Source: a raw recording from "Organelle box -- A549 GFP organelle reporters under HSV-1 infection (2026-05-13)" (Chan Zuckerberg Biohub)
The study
Live human A549 lung adenocarcinoma cells, each well carrying one of eight GFP-tagged organelle markers, are left uninfected or infected with mCherry-tagged herpes simplex virus 1 (HSV-1) at MOI 3 and imaged on a spinning-disk confocal every 3 h.

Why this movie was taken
It is one of 16 infected fields (well B2) with the GOLGA2 marker; 9 uninfected fields (well A2) are the control. Nobody chose it for what it shows. Four panels of one field: top left, GFP-GOLGA2 (Golgi apparatus), maximum projection that may not span the cells' whole depth; top right, label-free phase, one plane; bottom left, the virus's mCherry, which fills infected cells, one plane; bottom right, Hoechst (DNA), one plane. 0.352 µm per pixel. Eight frames, at 0, 3, 6, 9, 12, 15, 18 and 21 h after virus was added; cells can move, divide or detach unseen between frames. Fluorescence is shown with gamma 0.7 and fixed contrast, and the brightest parts can saturate. Bleaching, drift and focus are not corrected. Fields of one well may overlap and are not independent replicates.

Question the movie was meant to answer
Do the Golgi marker, cell shape, nuclei and viral mCherry signal change over 21 h after virus is added, and if so when and in which cells?

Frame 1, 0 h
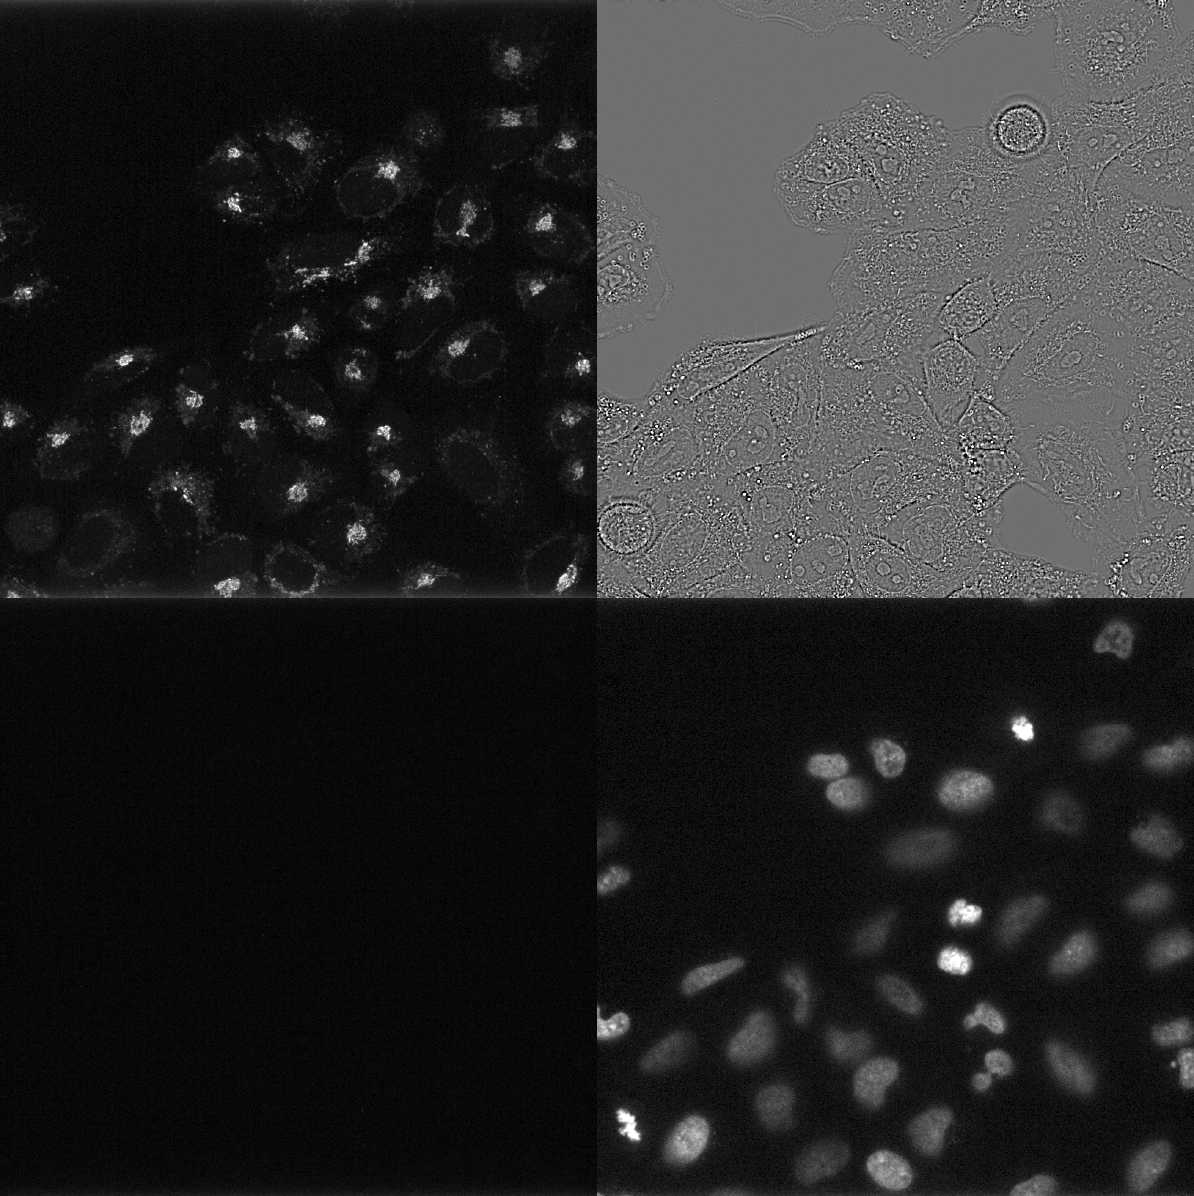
GOLGA2 (GM130) is a matrix protein on the cis face of the Golgi. It helps tether incoming vesicles and link stacks into a ribbon, which microtubules and dynein gather beside the nucleus. HSV-1 is known to replicate its DNA in the nucleus, send glycoproteins through the Golgi and take its final envelope from trans-Golgi or endosomal membranes; in Vero and Hep-2 cells and in neurons it fragments and scatters the Golgi (PMC5572415). The experiment asks whether that happens here, and whether it follows viral mCherry cell by cell.

At 0 h the cells show no detectable viral expression: mCherry is at background, as expected before incoming genomes have been transcribed, so it cannot yet tell which cells carry virus. The A549 cells form a spread, flat sheet with free edges, and most hold one compact GOLGA2 cluster against an oval nucleus. Two rounded cells are in mitosis, with condensed chromosomes and GOLGA2 dispersed into a faint haze, the normal mitotic disassembly of the Golgi. Two adjacent angular cells have small, bright nuclei and a compact Golgi each, so they are probably fresh daughters still decondensing their chromatin. A few interphase cells show only a dim GOLGA2 haze with puncta around the nucleus, as some uninfected cells do, and several nuclei are lobed. Scattered Golgi or condensed DNA alone will therefore not prove infection.

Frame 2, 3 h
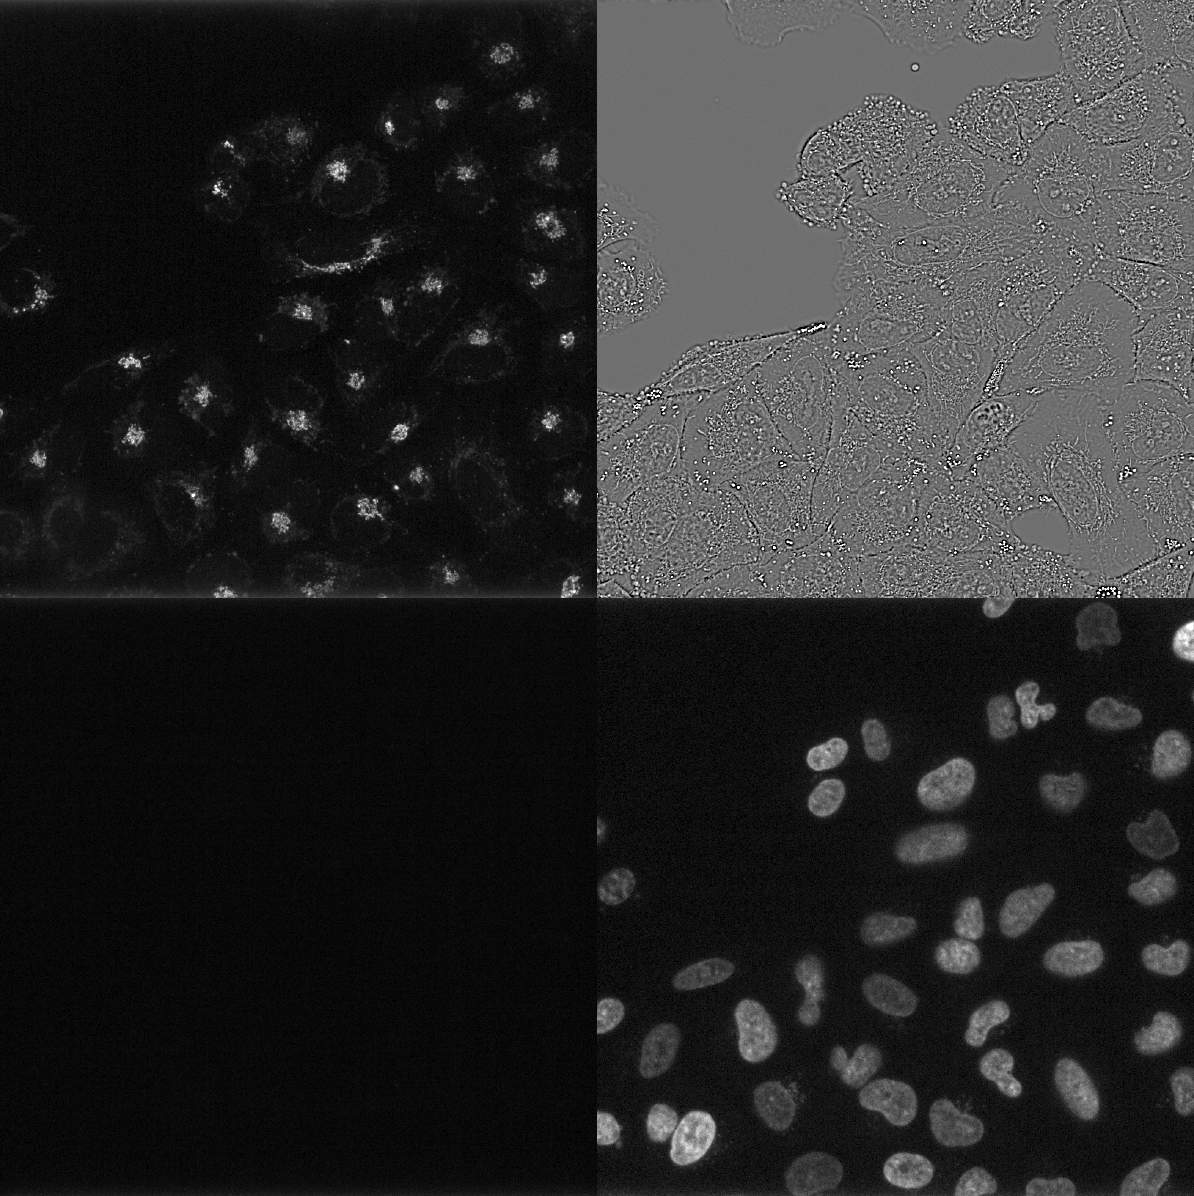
Over these 3 h the cells keep dividing and respreading, and infection is still undetectable. mCherry remains at background; entry and early viral transcription may have started, but too little reporter protein has accumulated to show it. The upper mitotic cell has been replaced by two flattened neighbours, probably its daughters, one with a strongly lobed nucleus. Each holds a compact GOLGA2 cluster, as expected once mitotic phosphorylation is reversed and dynein regathers the Golgi. The lower mitotic cell has also gone, probably divided. The adjacent pair of small, bright nuclei has enlarged and dimmed as its cells flattened, which fits daughters decondensing their chromatin.

Most cells keep a compact juxtanuclear Golgi, so there is no field-wide scattering. The cell at the left edge is an early exception: its cluster has opened into an arc along the nucleus, with a few separate puncta.

The small group at the free edge has drawn in its thin margin and parted from its neighbours. Ordinary motility could do this, but an early effect of the virus is also possible, because uninfected sheets keep spreading over the same hours. Sharper nuclei probably reflect focus.

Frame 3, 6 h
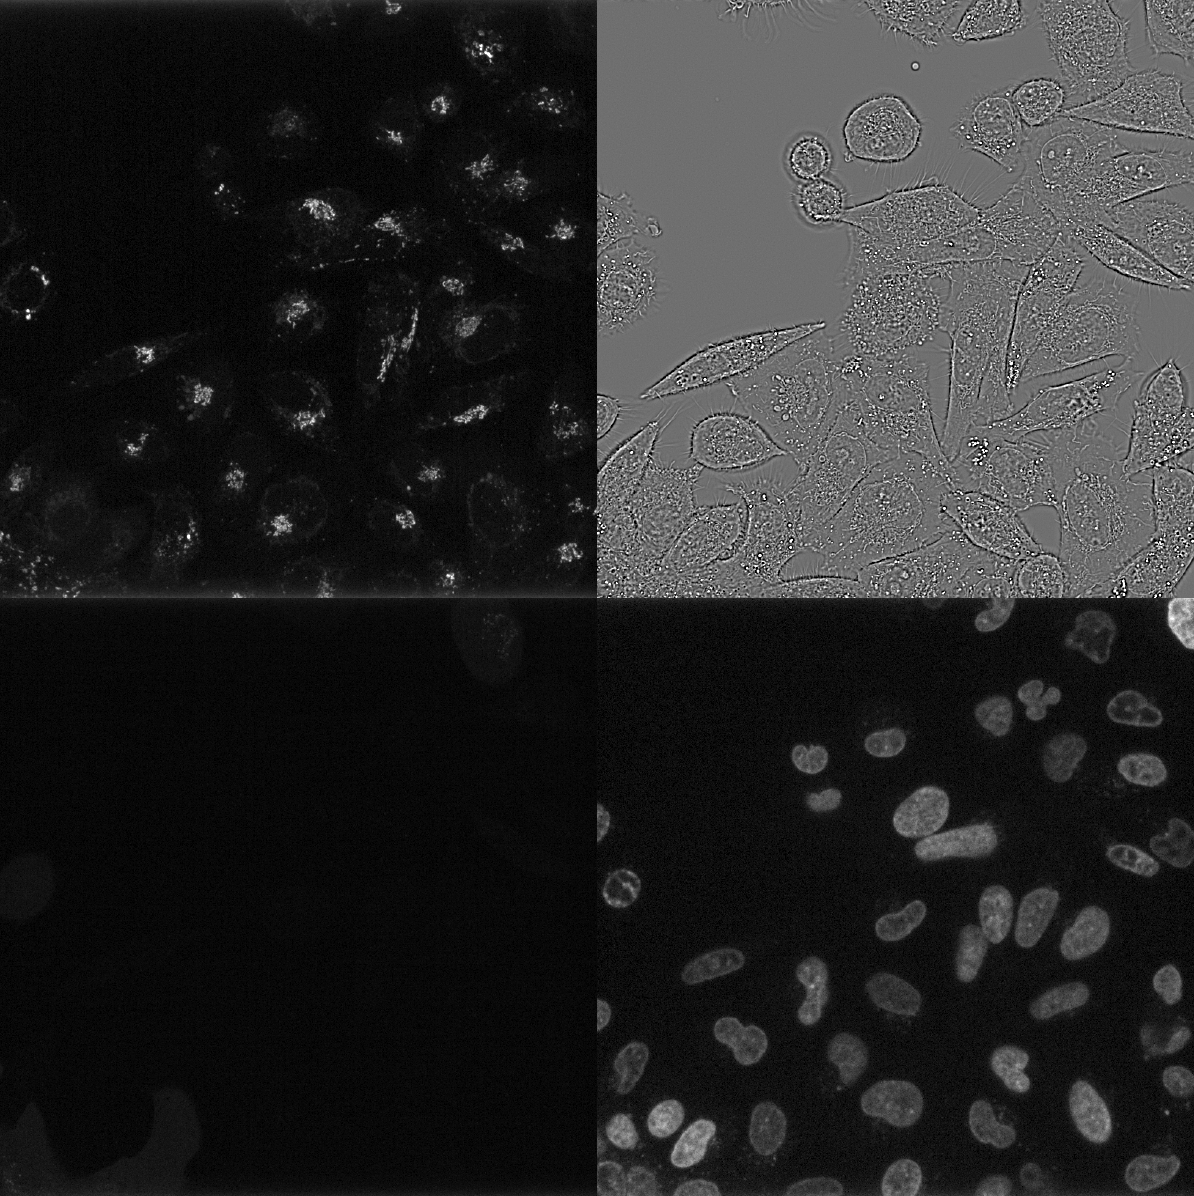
Infection is now visible in a minority of cells: faint mCherry fills one at the left edge, one at the upper right and several at the lower left. The lower-left signal is even across several nuclei with no visible internal boundary, so these cells may already have fused, though neighbours expressing equally could look the same. The upper-right cell also has small mCherry puncta over its nucleus, so reporter foci appear as early as the diffuse signal. The left-edge cell's Hoechst signal has become a rim with a few strands around dark spaces, which fits viral replication compartments displacing host chromatin. Other upper-right nuclei show similar hollows with little or no mCherry, so nuclear remodelling may precede detectable reporter, though nucleoli in sharper focus could mimic it.

The left-edge Golgi, an arc at 3 h, now surrounds the nucleus as separate clumps, and lower-left cells hold GOLGA2 puncta. Most mCherry-negative cells keep compact clusters.

Cells are also contracting: the sheet has opened gaps, with fine retraction fibres, and the free-edge group has rounded up. Its nuclei are not condensed, so this is not mitosis. Uninfected sheets close their gaps over the same interval, so infection is the probable cause of the lost adhesion even where mCherry is absent, although a difference between wells remains possible.

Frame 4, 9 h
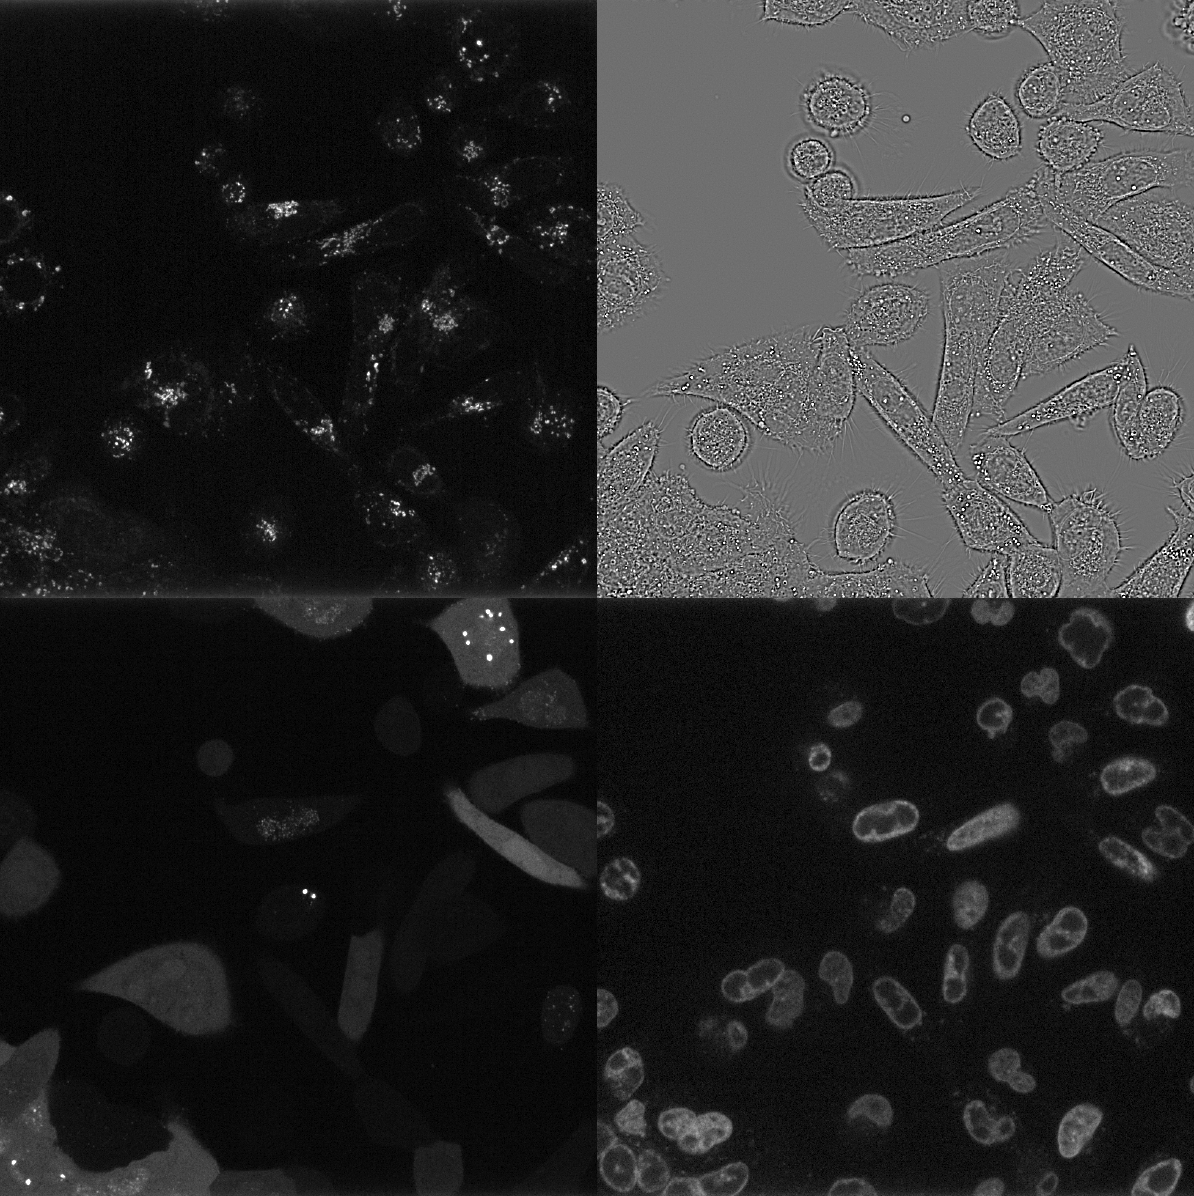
The infection has moved from a few cells to much of the field, at very different rates. mCherry now fills many cells, brightly in some and barely in others. Many nuclei have cleared into a thin Hoechst rim around one or two large dark spaces, as expected when viral replication compartments grow and push host chromatin outward. Several upper-right cells with hollow nuclei at 6 h are now mCherry-positive, which supports nuclear remodelling preceding detectable reporter. mCherry foci over the nuclei are larger and occur in more cells, possibly viral assembly or protein aggregation.

Some cells have probably fused. A spindle cell and the flat neighbour beside it, separate at 6 h, are replaced by one outline evenly filled with mCherry, holding both sets of nuclei and two GOLGA2 clusters. Viral glycoproteins at the cell surface could cause this, though the merging itself fell between frames.

GOLGA2 changes lag and vary: one hollow-nucleus cell with dim mCherry still has a compact cluster, whereas the left-edge and brightest upper-right cells have separate bright clumps and puncta, so their ribbon has probably broken up.

Cells have drawn in further into spindles and rounded forms trailing retraction fibres, including some with little mCherry; bare substrate has grown from about 24% to 32% of the field. One small free-edge cell now has mCherry and a hollow nucleus, favouring infection as the cause there.

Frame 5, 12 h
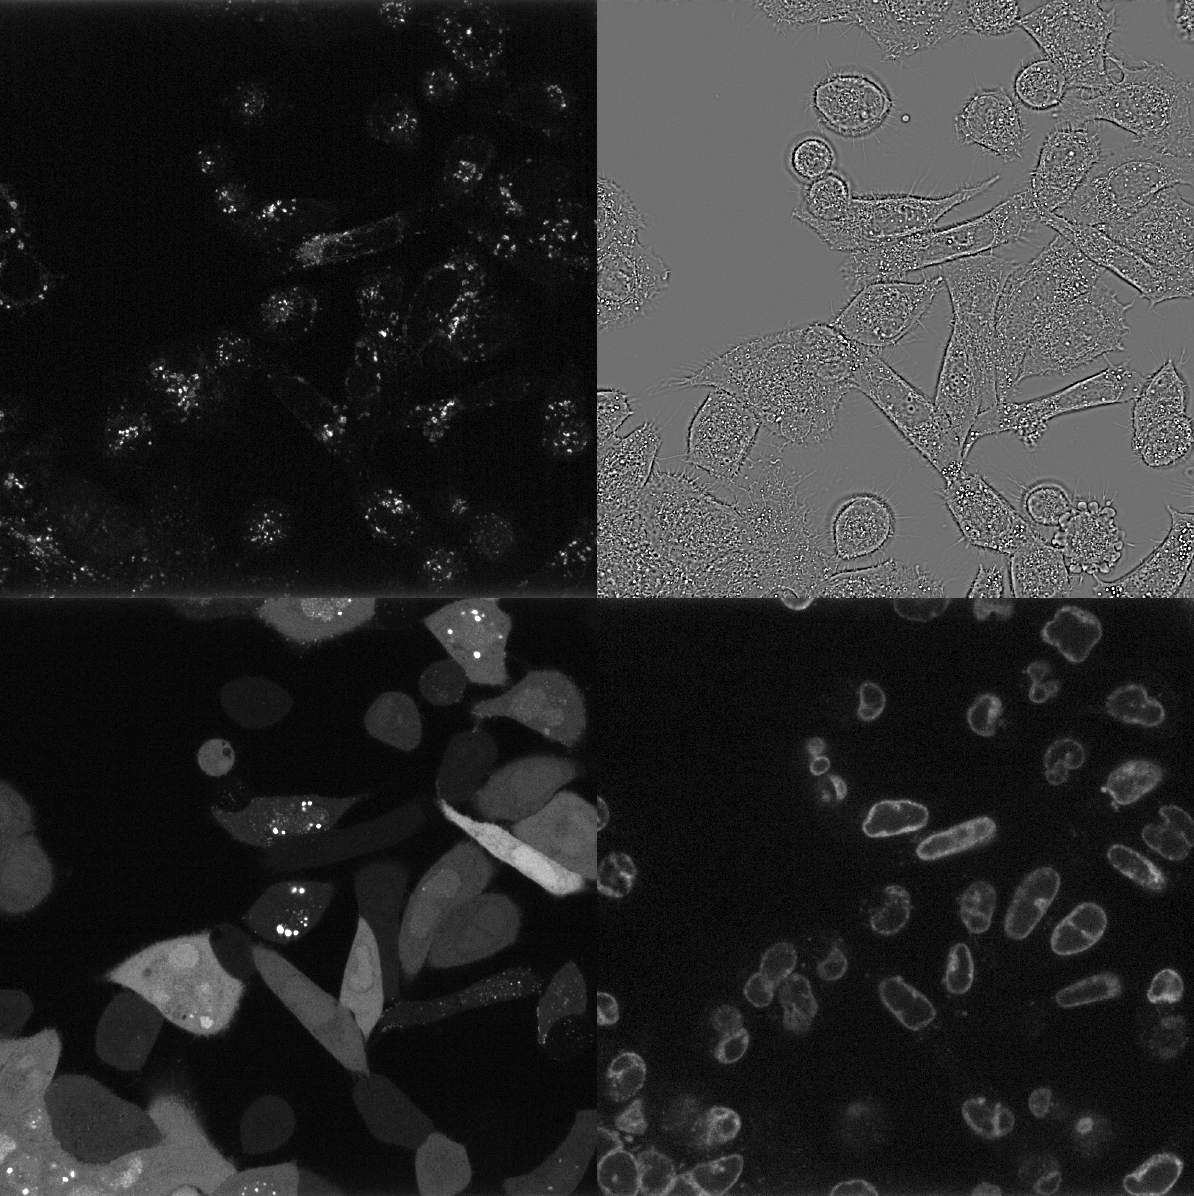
Viral gene expression has now spread to nearly every cell, so 9 to 12 h is the broadest rise so far, though levels still differ greatly between neighbours. The remaining free-edge cells now carry mCherry, dimly or as puncta, which supports infection as the cause of their earlier rounding. Reporter foci have multiplied and enlarged in and around several nuclei, probably viral assembly or aggregation, and more nuclei have hollowed to a Hoechst rim.

Golgi dispersal now follows more closely. The hollow-nucleus cell that still had a compact cluster at 9 h now has separate GOLGA2 clumps, and the central pair has puncta spread around its nuclei, whereas an elongated cell with very dim mCherry keeps its Golgi gathered.

Contraction has stopped advancing: several rounded cells have flattened again while others stay drawn in, so the bare area is unchanged. One lower-right cell has rounded and is blebbing. Its nucleus was large at 9 h and looks small probably because the single Hoechst plane now cuts only its edge, so blebbing may mean contraction rather than death. It shows no clear mCherry, so infection cannot be assigned as the cause.

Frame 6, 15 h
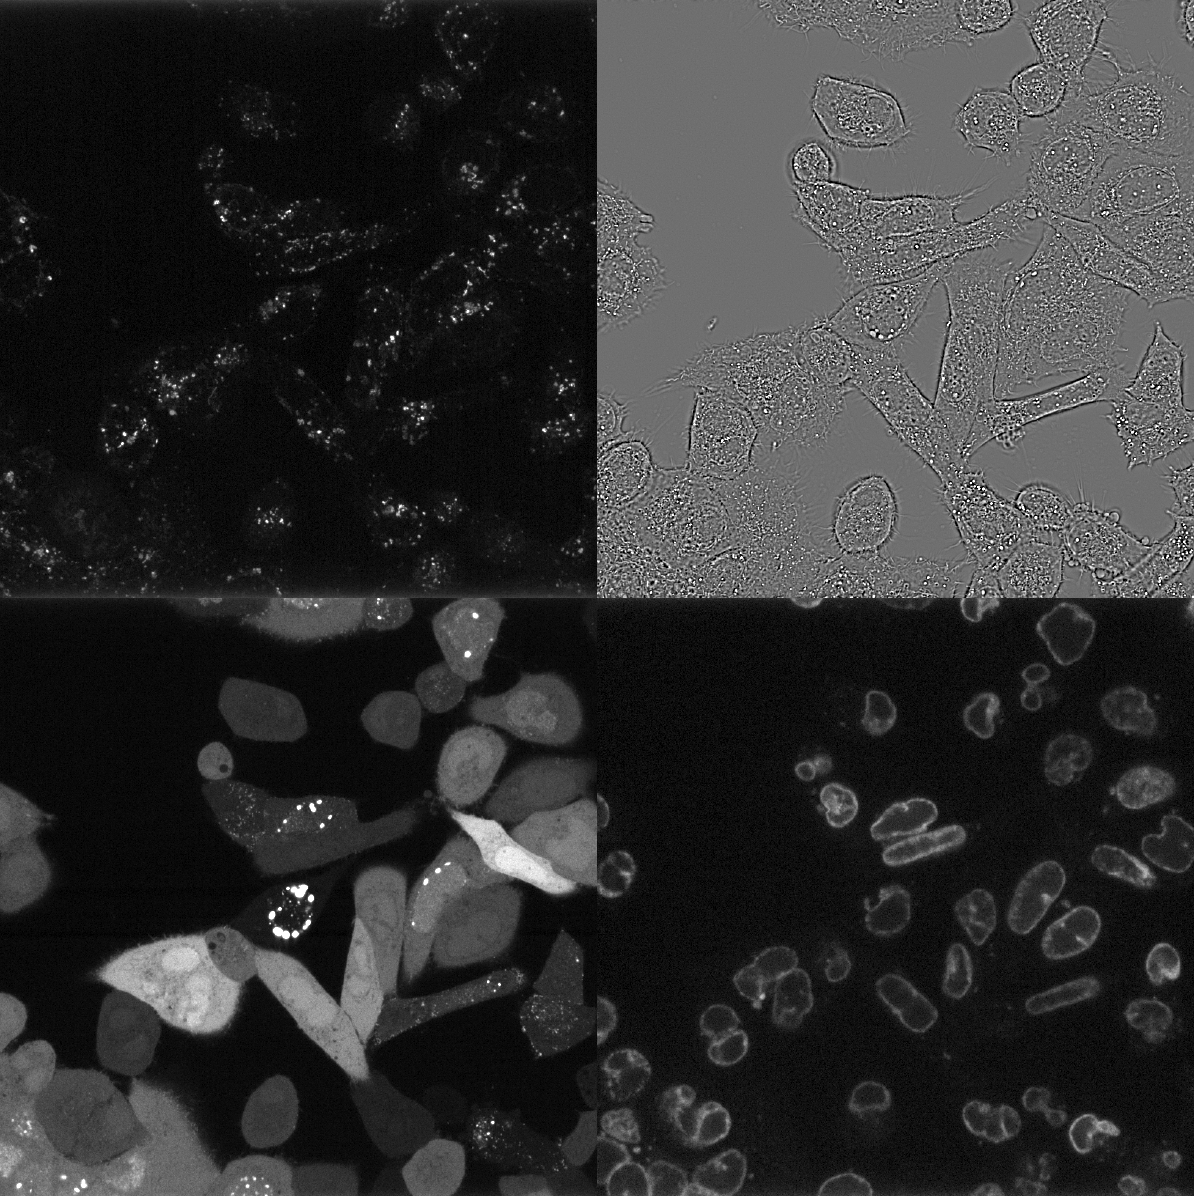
Infection is now deepening within cells rather than recruiting new ones. Several slow starters, including the spindle cell beside the central pair, have gone from barely detectable to strong mCherry, while many early cells have brightened further, often most in the nucleus. In one central cell the foci have grown into a beaded ring at the nuclear edge as its diffuse mCherry fell by roughly half, so reporter is probably being concentrated into them. A cell in the adjacent pair has begun a similar row of foci. Viral assembly sites or aggregates both remain possible.

The Golgi is losing its one-sided position as well as its large pieces. The elongated cell that kept its Golgi gathered at 12 h now has strung-out GOLGA2 puncta, with a modest mCherry rise, and across the field more cells have fragments on several sides of the nucleus. Clumps are smaller and dimmer. Bleaching explains only part of this, since uninfected Golgi lose far less signal over the same time and stay compact.

Several rounded cells, including free-edge ones, have respread, so they remain adherent and active. The lower-right blebbing cell has also flattened and now carries mCherry puncta, which argues against death and shows it to be infected.

